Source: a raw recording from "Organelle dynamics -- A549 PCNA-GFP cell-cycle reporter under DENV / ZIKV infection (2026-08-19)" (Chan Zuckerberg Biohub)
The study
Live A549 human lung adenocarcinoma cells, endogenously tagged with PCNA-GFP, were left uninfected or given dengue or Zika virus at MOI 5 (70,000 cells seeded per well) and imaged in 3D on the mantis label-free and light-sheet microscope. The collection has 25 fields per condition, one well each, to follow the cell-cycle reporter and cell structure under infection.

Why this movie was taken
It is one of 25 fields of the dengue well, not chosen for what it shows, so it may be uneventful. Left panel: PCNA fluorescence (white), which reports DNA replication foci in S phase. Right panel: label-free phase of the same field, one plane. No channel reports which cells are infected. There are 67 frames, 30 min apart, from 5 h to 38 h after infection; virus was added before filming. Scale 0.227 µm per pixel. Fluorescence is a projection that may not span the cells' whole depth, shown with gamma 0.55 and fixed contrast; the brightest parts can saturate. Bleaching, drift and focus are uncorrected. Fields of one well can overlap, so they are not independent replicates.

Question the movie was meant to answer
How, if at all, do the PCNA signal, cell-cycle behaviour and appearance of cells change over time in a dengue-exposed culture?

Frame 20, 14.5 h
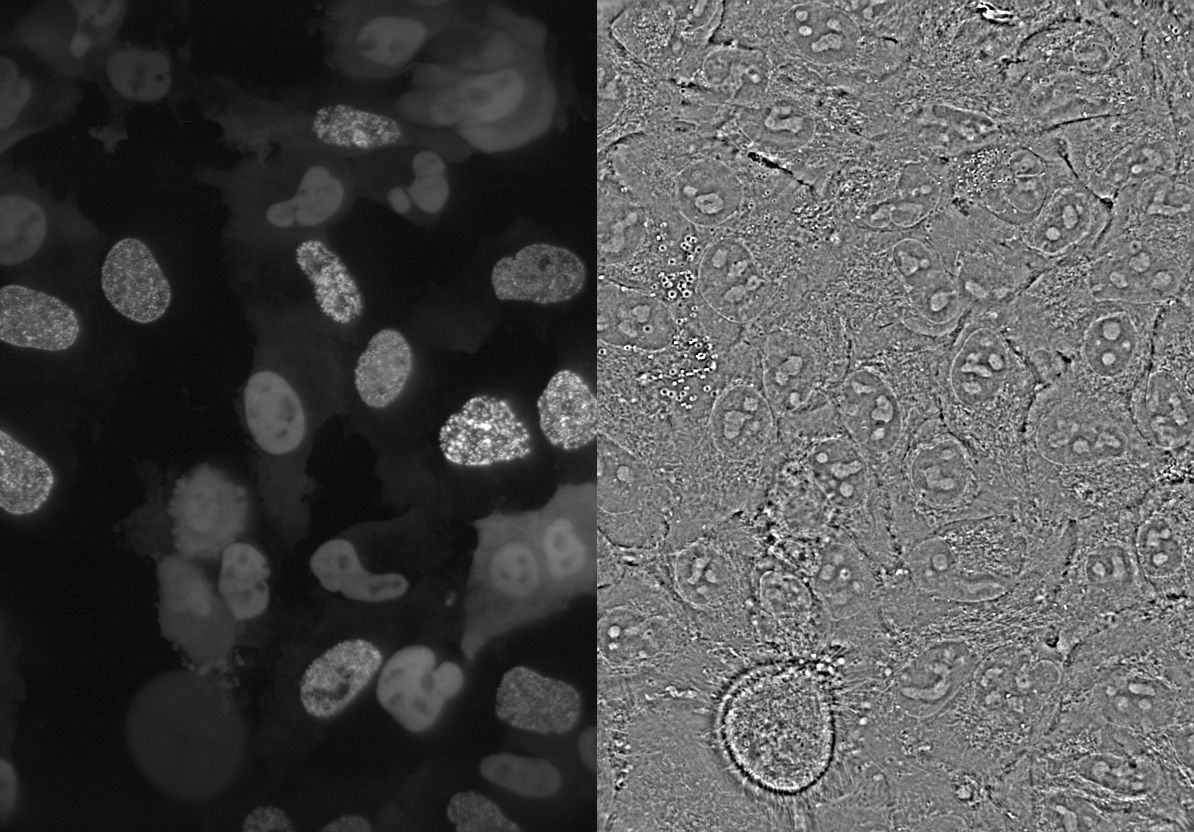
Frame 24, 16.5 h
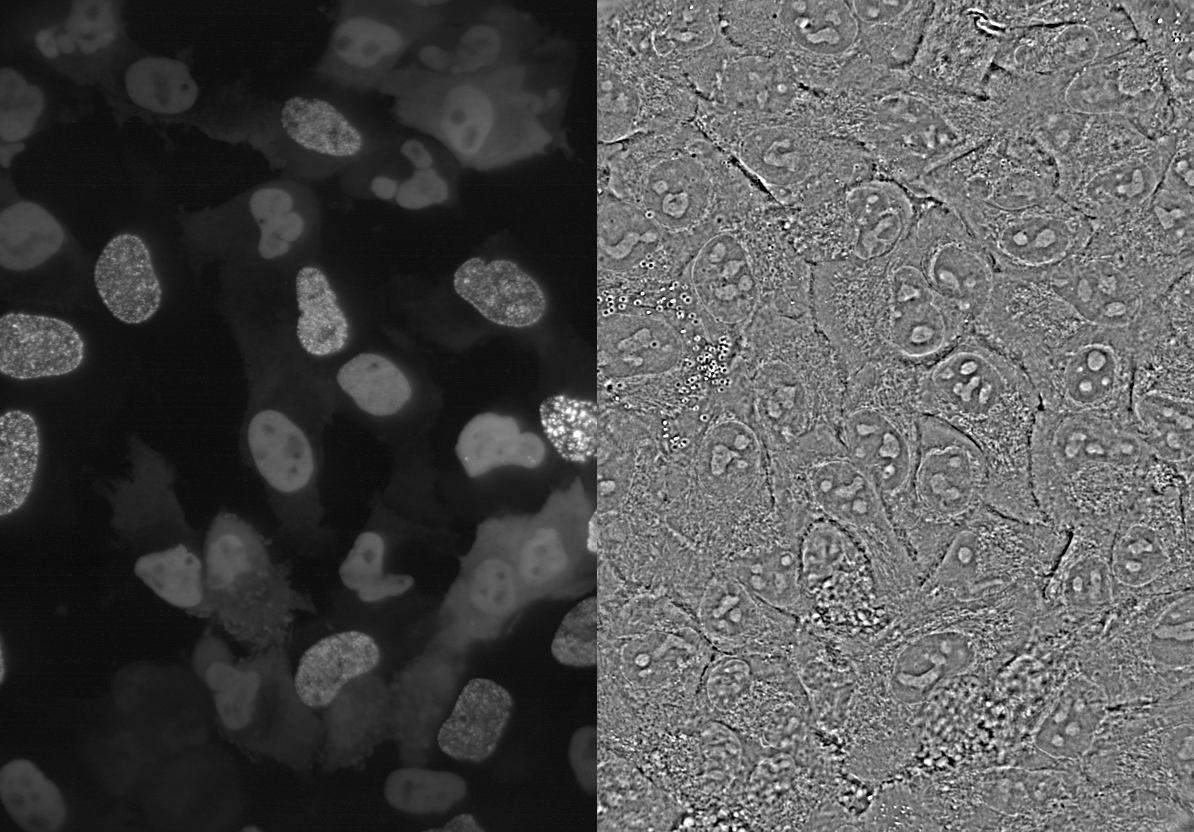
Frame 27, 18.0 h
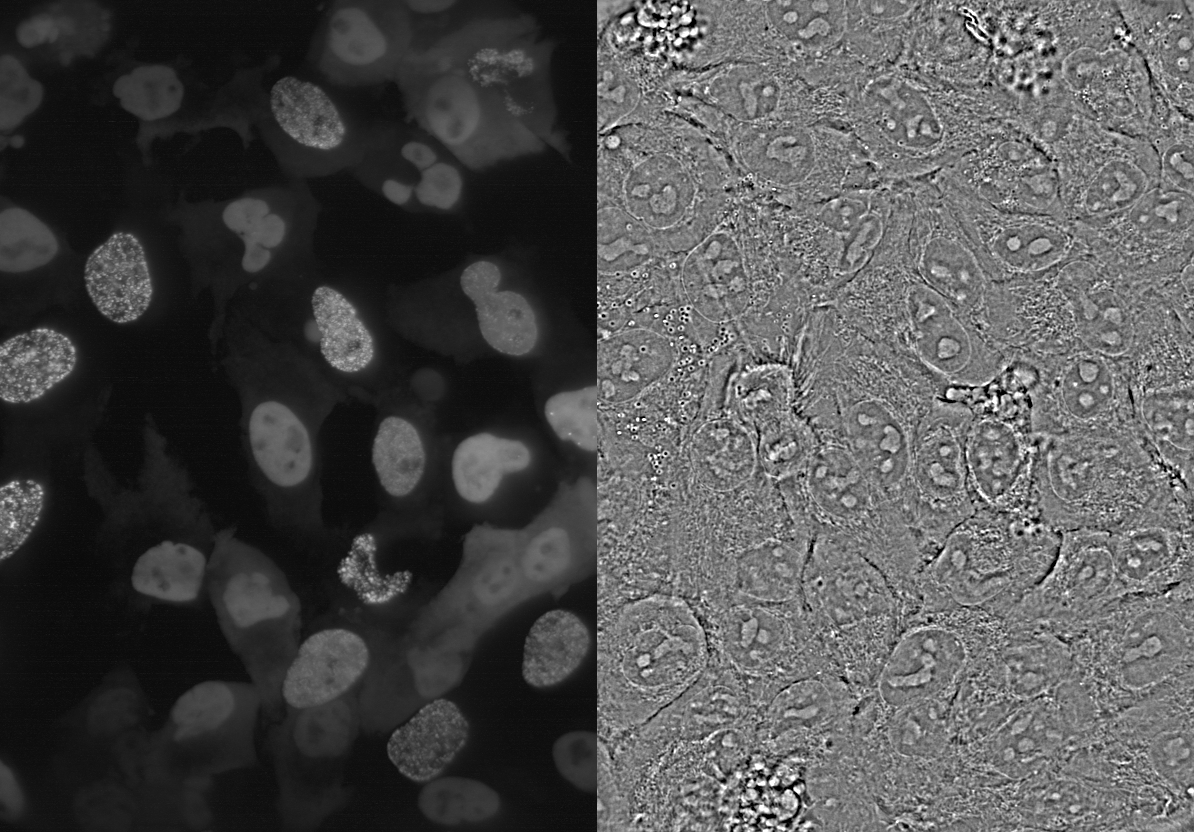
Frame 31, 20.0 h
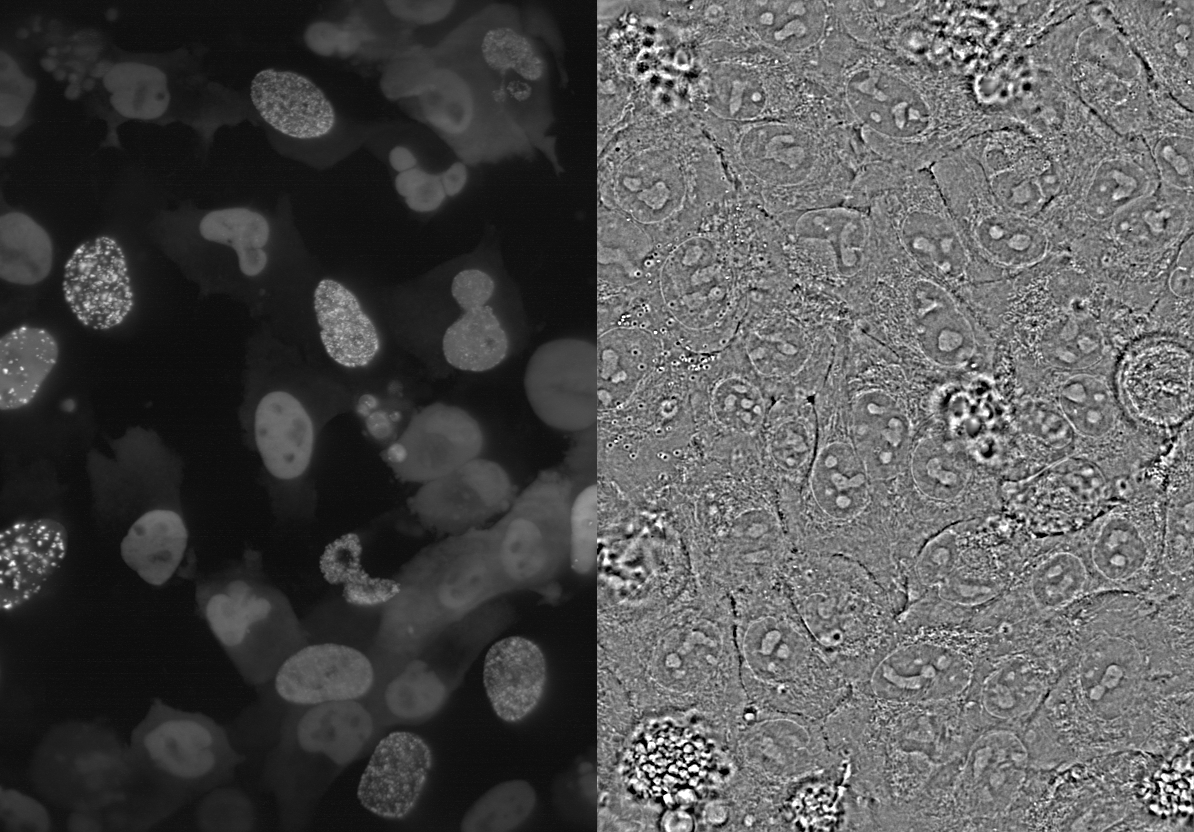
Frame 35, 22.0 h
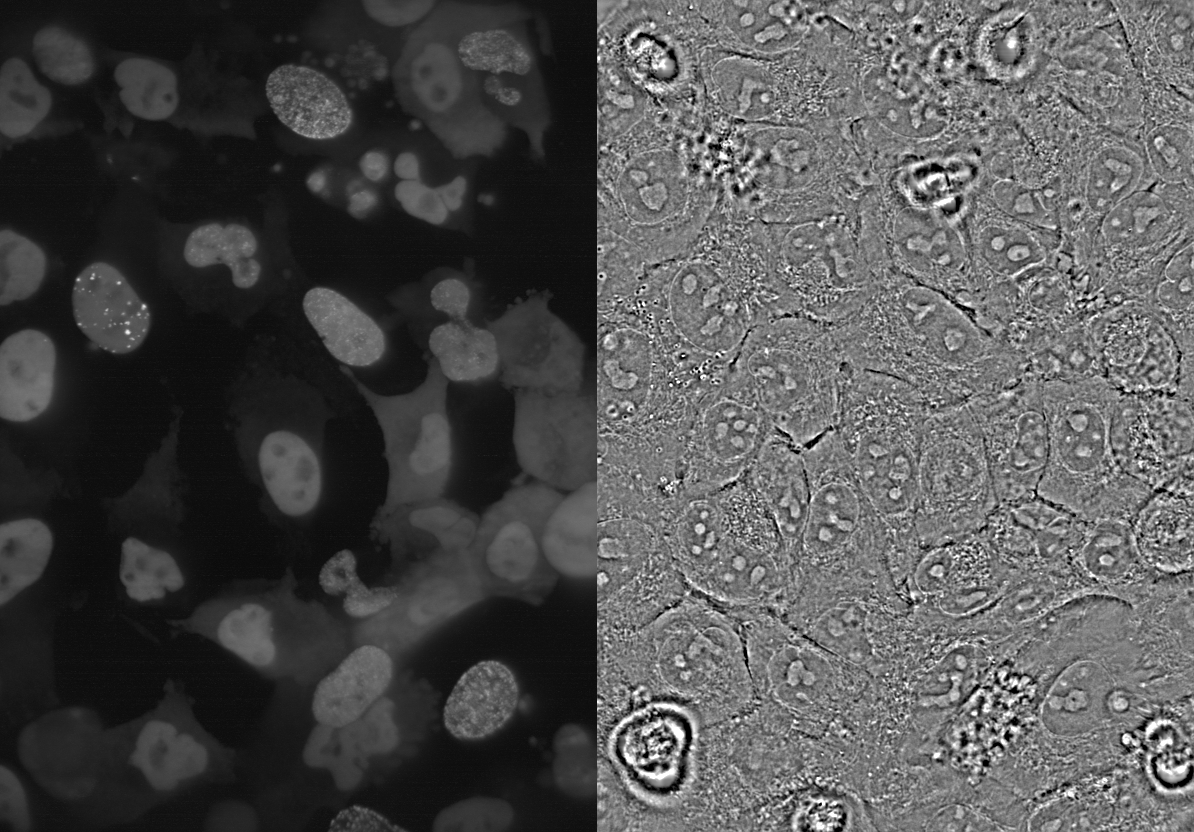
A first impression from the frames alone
Fine replication foci fade without a coarse late-S stage, often hours before apoptosis-like death. Seen: several speckled nuclei become nearly even without gathering few large foci. Examples are the central oval by 15.5 h, the two-lobed upper-right one by 17.5 h, the lower oval by 18.5 h and the upper oval by 25 h. The notes count seven such nuclei, six of which later died. At similar times the bright right-hand nucleus (14.5 to 16.5 h) and the upper-left nucleus (20 to 22.5 h) coarsened and cleared normally, which argues against focus drift or bleaching. Established: foci normally coarsen as late domains replicate. Inference: replication may stall or be abandoned (checkpoint, nucleotide shortage, early caspase activity) well before visible death, which would make lost PCNA texture an early predictor of death.

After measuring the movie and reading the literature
Some dengue-exposed cells lose DNA-copying spots early
In three dengue-exposed fields, 17 of 59 cells that stopped copying DNA lost their copying spots without the normal final stage, all from 13.5 hours after virus was added, against 0 of 17 in two uninfected fields; 10 of the 17 died within hours, but at least 5 lived on for 12 hours or more.

What cannot be tested comes first. No channel shows infection, there is no DNA-synthesis label, and the raw stacks are not available. An even PCNA pattern is therefore a proxy for stopped copying, and a viral cause is an inference from one well per condition.

A cell copying its DNA shows PCNA spots that are coarse-looking at onset, fine in the middle and few and large at the end. As texture this is a U-shaped curve ending in a peak of 0.4-0.6. All 17 scorable exits in two uninfected fields ended coarse; the lowest peak was 0.37.

The reader's nuclei are real. In the main movie 6 of 19 exits lost fine foci with no late peak, at the times given. Over three dengue fields the count is 17 of 59, all from frame 18 (13.5 h) onward: 17 of 40 late exits against 0 of 12 in controls. With a stricter cut-off it is 12 of 59. Most late dengue exits, 23 of 40, were still normal.

Projection, gamma and missing focus correction could mimic a fade. Neighbours in the main movie kept their texture (medians 0.87-1.14), nuclear PCNA stayed at 0.76-1.11, and faded nuclei stayed even for up to 21 h, so this is unlikely. But edge sharpness also fell, by up to about 40%, and I lack a matched test on coarse exits. A Zika field gave 4 of 14, all within 1.5 h and with neighbours falling too, so I set it aside.

The fades came 3.5-10.5 h after tracked onset, against 14-25.5 h to the coarse exit in controls; dengue cells with normal endings took 8.5-17.5 h, so the ranges overlap slightly. None of the 17 was seen to divide, but only five were followed long enough (12-21 h) for that to mean much. I put 0.8 on S phase being cut short and 0.7 on dengue exposure, not the well, as the cause.

The reader's idea that the fade foretells death is not upheld: 10 of 17 died in 2-7 h, five lived on, two were lost, and some normally exiting cells died as well. Early caspase action may explain the ten but hardly the five.

The nearest opened paper shows that the integrated stress response slows replication forks in drug-treated U2OS cells; another shows dengue and Zika activating that response in A549 after 12 h. The link is untested, and reduced histone supply has been suggested to delay PCNA removal, which speaks against it. New here is the live single-cell timing. Next: blind scoring of all 75 fields with z-stacks and a second control well; EdU, viral antigen, gammaH2AX and p-eIF2-alpha in cells fixed after a fade; and PKR-null cells.

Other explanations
1) Focus, bleaching, or foci outside the projected depth: 0.07. For: no correction, projection may not span the nucleus, edge gradient fell up to about 40%. Against: median neighbour ratio 0.87-1.14 in main, the even state lasts up to 21 h, 0 of 17 in controls.
2) Coarse stage missed between frames: 0.03. Against: in controls coarsening builds over several hours.
3) Early caspase action as the first step of dying: 0.2. For: 10 of 17 died in 2-7 h. Against: 5 of 17 kept smooth nuclei for 12 h or more. May apply to the ten and not the five.
4) DNA-damage checkpoint, dNTP shortage, p21 or interferon response: 0.3 together, untested. For: DENV-4 raises gammaH2AX (PMC13462168). Against: starved or checkpoint-stalled forks often keep PCNA foci (established knowledge).
5) Well-specific stress (crowding, debris, dying neighbours): 0.25. For: one well per condition; dengue fields hold more cells (about 30-40 objects a frame against about 15-25) and more corpses. Against: neighbours in the same field complete S phase; early exits in the same well are all normal, though debris was also less then.

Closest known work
NEAREST, opened in passages: PMC7366693: drugs that activate the integrated stress response in U2OS cut EdU uptake and fork speed within 1 h, via loss of histone synthesis; virus is only discussed. Same: a stress known to be triggered by viruses halts DNA copying. Differs: no infection in the passages read, no live PCNA, no cell fate. LEFT AS NEW: live single-cell timing of PCNA foci lost mid-S in dengue-exposed cells, and survival of some afterwards.
PMC10653888 (opened): DENV4 and ZIKV raise p-eIF2-alpha in A549 after 12 h, peak 24 h; translation arrest with DENV4 only. No DNA synthesis in the passages read.
PMC13462168 (opened): DENV-4 causes gammaH2AX and suppresses repair-gene transcripts in bulk (day 5 data). No S-phase dynamics in the passages read.
PMC9093132 (opened): Zika in neural progenitors gives DNA damage and unscheduled mitosis, close to the opposite outcome.
PMC9937006 (abstract only): coronavirus polymerase binds pol delta, S-phase arrest.

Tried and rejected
Removed after viewing: debris or identity switches (main k0, k8, k15, k16 late hits, k25, k58, k150; 0098 k17, k23; 0008 k30). One control hit, 0039 k10 (peak 0.17), was also removed as a dim nucleus not in S phase beside a speckled neighbour; kept, the control would be 1 of 18. A control nucleus in 0039 (track 14 of a check, peak about 0.37) faded gradually at the very end, too late to score. 0098 k55 faded gradually with partial return of foci and was not counted. Loss of nuclear PCNA protein was rejected (0.76-1.11). Bleaching was rejected by later foci of full contrast. Focus is made unlikely, not excluded. Field-overlap test was uninformative for small overlaps: the control pair scored as high (0.55 against 0.38-0.58). S-onset cohorts were too truncated for survival statistics. Correction to my first draft: neighbour medians in main are 0.87-1.14, the edge change is not always modest, and the Zika evidence is downgraded.

